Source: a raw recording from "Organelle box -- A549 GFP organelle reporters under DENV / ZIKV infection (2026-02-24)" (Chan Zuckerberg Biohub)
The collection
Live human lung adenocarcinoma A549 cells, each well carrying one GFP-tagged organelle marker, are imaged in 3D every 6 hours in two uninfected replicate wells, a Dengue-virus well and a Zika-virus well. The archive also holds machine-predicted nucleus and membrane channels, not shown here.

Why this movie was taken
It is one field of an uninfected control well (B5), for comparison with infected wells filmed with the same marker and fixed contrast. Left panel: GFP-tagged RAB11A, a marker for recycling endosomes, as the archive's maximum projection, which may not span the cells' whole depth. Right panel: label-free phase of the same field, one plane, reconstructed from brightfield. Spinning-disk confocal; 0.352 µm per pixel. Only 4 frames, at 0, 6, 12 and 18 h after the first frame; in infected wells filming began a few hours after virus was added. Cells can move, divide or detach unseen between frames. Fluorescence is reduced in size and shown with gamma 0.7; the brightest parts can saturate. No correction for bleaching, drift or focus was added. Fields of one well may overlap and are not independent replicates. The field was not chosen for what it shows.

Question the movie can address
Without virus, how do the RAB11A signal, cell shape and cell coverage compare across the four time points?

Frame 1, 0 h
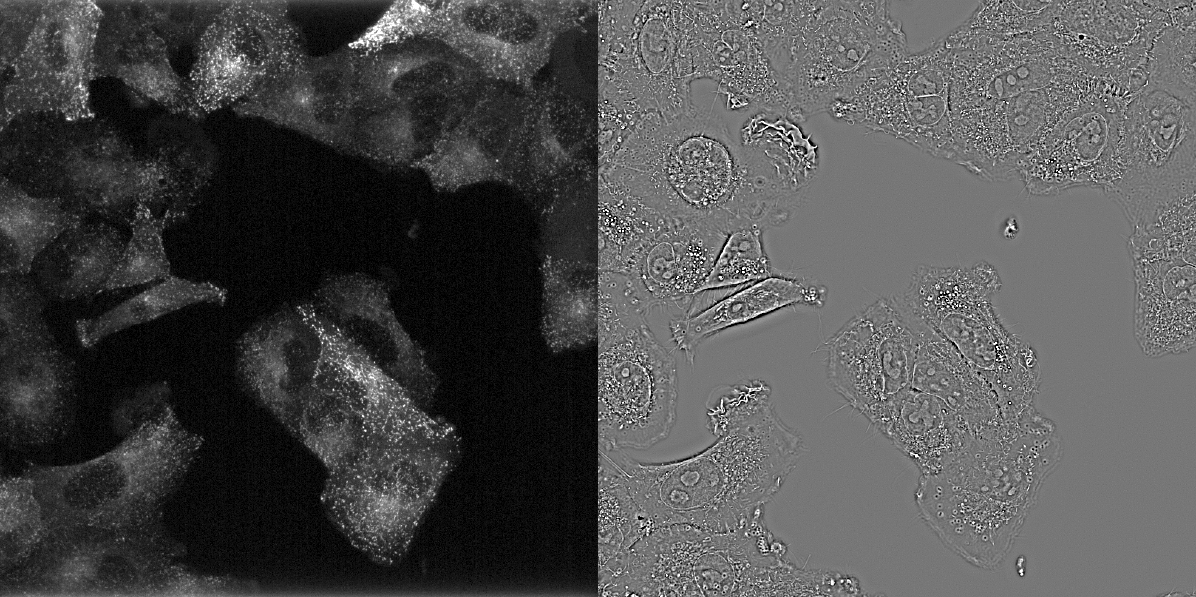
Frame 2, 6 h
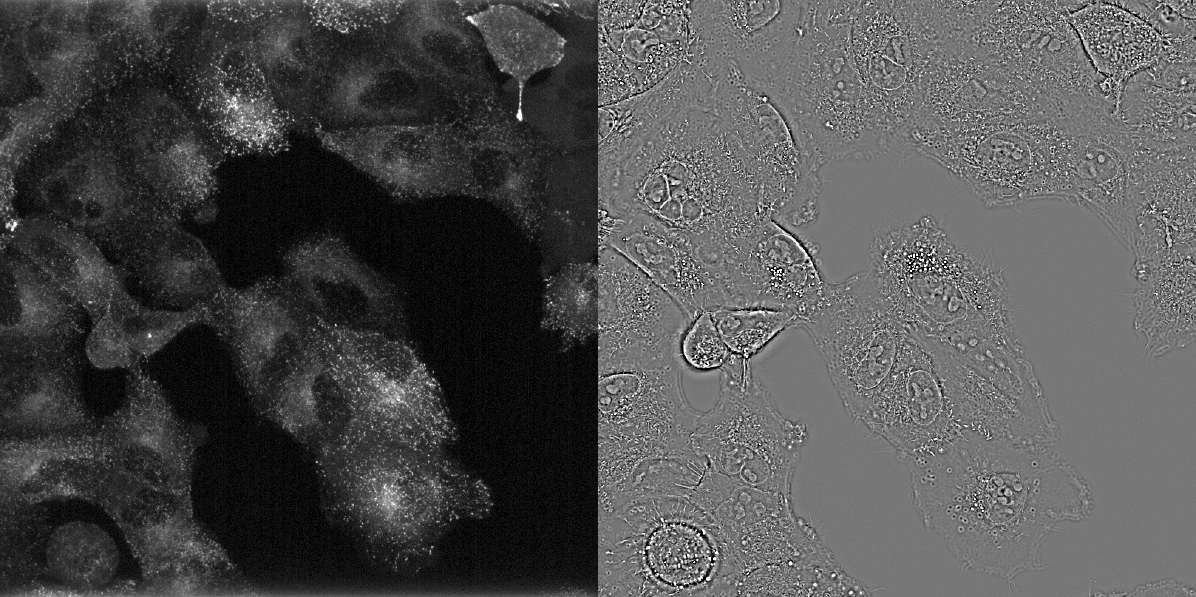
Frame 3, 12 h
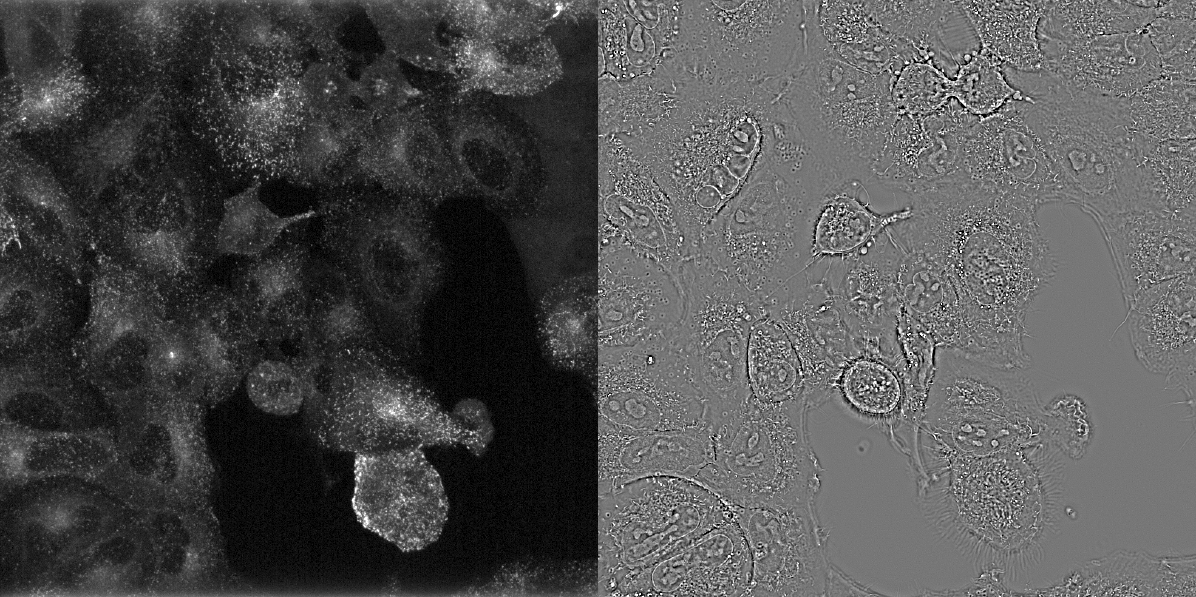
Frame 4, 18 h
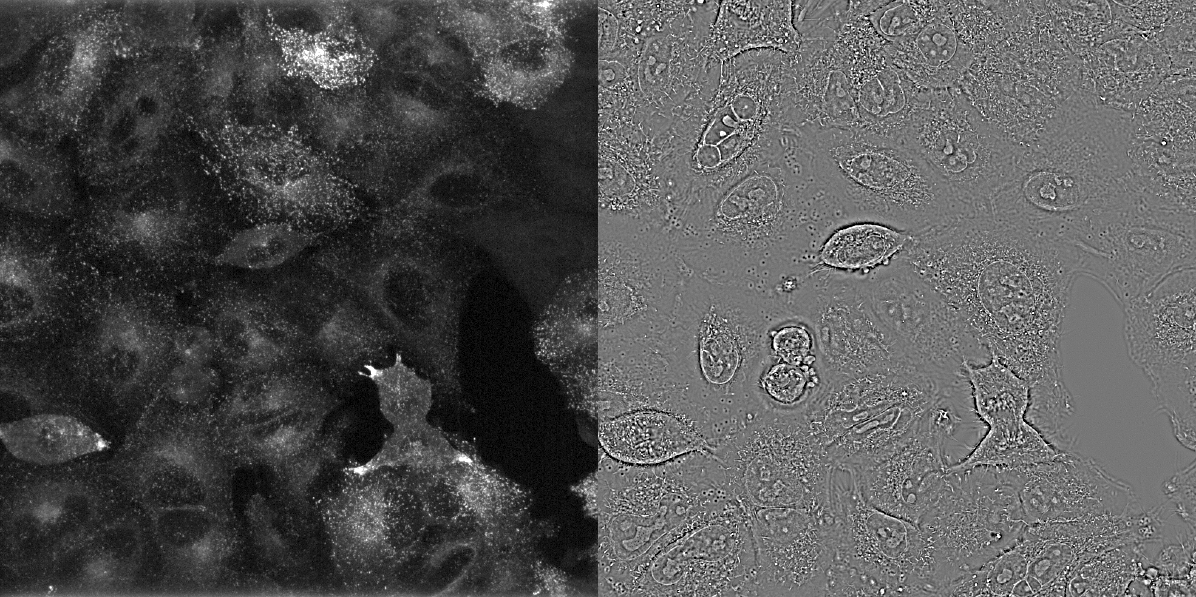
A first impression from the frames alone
Paired nuclei with outward-facing, mirrored RAB11A foci occupy the places of two earlier round cells. Twice, a round cell without a focus is followed within 6 h by two parallel nuclei, each with RAB11A on its outer side. The simplest inference is mitotic dispersal, then rebuilding of recycling pools around centrosomes on the far sides of the daughters. The repeated outward polarity suggests that division geometry sets where the pool re-forms. The earlier pair still lies side by side at 18 h. No division was followed, and a binucleate cell could also show paired nuclei, especially where one broad outline surrounds both at 12 h.

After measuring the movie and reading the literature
Side-by-side nuclei with recycling endosomes facing apart
Twice in this uninfected field, a rounded cell is replaced within six hours by two parallel nuclei whose recycling-endosome clusters lie on their outer sides; they are probably newly divided cells, but other close neighbours point their clusters apart about as often, so division is not shown to set the direction.

Both described events are in the images, but the claim that division geometry sets the direction failed the test that could be run here. A filmed division and a membrane channel, both needed to prove sisterhood, were not available.

At 6 h a rounded cell sits near the lower left corner; at 12 h two elongated parallel nuclei occupy its place and stay together at 18 h. A second round cell at 12 h is followed about 10 µm away at 18 h by two slim parallel nuclei. The round cells hold scattered RAB11A puncta (peak/median 1.28-1.44); the paired cells have compact pools (1.9-2.9). Profiles show maxima outside two dark nuclei in both pairs. The corner pair is strongly mirrored (cosines 1.0/1.0); the slim pair is less so (0.40/0.59) and fails a strict rule that both exceed 0.5.

Sisterhood is inferred. In another field of the same well, a tight round doublet is followed 6 h later by a mirrored pair. Two cells that look binucleate hold RAB11A between their nuclei, in 4 of 4 images. The pairs here do the opposite, so two cells is the better reading, least secure for the corner pair, whose border ridge is weak. Against a simple rule, only 3 of 11 rounded cells or doublets examined gave a clear mirrored pair; one was weak, one gave two nuclei sharing a central pool, and six gave no assignable pair.

Across hand-annotated control fields, both pools were outward in 4 of 10 independent parallel pairs and 6 of 13 other close neighbours (mean cosines 0.68 and 0.54, P = 0.16; P = 0.08-0.40 over eight other settings). The parallel pairs alone do not clearly exceed random cytoplasm (P = 0.12). Doublets near division are not consistently outward either. The numbers are small and annotation was not blind, so a modest sister effect is not excluded. What sets the direction is untested; contact and nuclear position are my preferred account.

Maximum projection may hide a pool in a tall round cell, so 'no focus' there is uncertain; it is unlikely to create mirrored foci at two times.

Nearest known work, PMC8933627, shows Rab11 endosomes at daughter centrosomes that then move toward the bridge in HeLa and zebrafish. PMC2893098 shows that centriole paths vary by cell line, some staying near the pole. What is left as new is a later outward position in a few A549 pairs, an ordinary extension. A decisive test is filming RAB11A, DNA and centrosomes every few minutes, comparing sisters with non-sisters matched for contact.

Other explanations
1. Division axis sets the direction: about 20%. For: strong symmetry in A and C. Against: no excess over other neighbours; younger doublets are not outward. In the main 18 h doublet one focus faces the sister and one faces out; in the main 12 h dumbbell and the uninfected2_0 6 h doublet foci are central or slightly inward.
2. Binucleate cell with pools on outer sides: about 15% for A (one broad phase outline, weak GFP ridge), about 5% for B. Against: the two apparent binucleate cells have central pools. Those two were identified by appearance, one is infected-well, so they are a thin reference.
3. Unrelated cells moved into the site: about 10-15%. For: 6 h gaps. Against: matched nuclei, same place.
4. Imaging. Maximum projection could hide a pool in a tall round cell (by blur or by lying outside the projected depth), so the 'round cell without focus' half could partly be produced this way; the raw stack is not available to check. Projection can also shift the apparent side of a pool lying above a nucleus. It is unlikely (under 5%) to make mirrored foci in A at both 12 and 18 h. No averaging was involved; sampling every 6 h is why no division is seen.
5. Pull toward free space or a leading edge: not separable here from contact geometry.

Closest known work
Nearest: PMC8933627 (opened, passages). Same: Rab11 endosomes gather at daughter-cell centrosomes from anaphase through pre-abscission in HeLa and zebrafish cells. Differs: there the centrosome and its Rab11 pool move TOWARD the bridge, at an earlier stage. Left as new: only the later, outward position in a few A549 pairs, not shown to be special to sisters.
PMC2893098 (opened, passages). Same: daughter centriole position in epithelial lines; some stay near the cell pole; migration to the bridge in about one third of MCF 10A, half of HeLa, no KP-7.7 cells. Differs: centrin, not RAB11A; not A549; during cytokinesis.
PMC8834581 (opened, passages). Review: Golgi dispersed in mitosis and rebuilt in each daughter; no sister-pair angles in the passages read.
PMC3310825 (abstract only). Rab11-FIP3 controls interphase recycling-endosome distribution.
PMC13475681 (abstract only). Unequal inheritance of recycling endosomes at cytokinesis.

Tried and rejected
A first detector (Voronoi territories, wide smoothing) gave mean cosine 0.37 for 12 sister-like pairs against 0.17-0.33 for others and often picked brighter neighbouring cells. It was replaced by hand-drawn ellipses with a 25-px rim. That first ellipse count, 5 of 11, included A at both times; with A counted once it is 4 of 10. Restricting other neighbours to nuclear gaps under 20 px, closer to the 0-17 px of the parallel pairs, left 8 pairs; at the rim-25, sigma-4 setting the mean was 0.53 to two uses of the last sweep setting, 2 of 8 there at rim 30, sigma 6; so too few to decide. The ellipse detector misplaces the right-hand focus in uninfected1_7 (456,322), judged by eye, so the parallel score may be low; scoring was not blind to GFP, which may bias either way. 'Other neighbours' may include unseen sisters, and the rim can take in a third cell. The dense bright cluster in uninfected2_0 was not scored. Searches ended at the limit, so binucleate centrosome clustering was not searched.

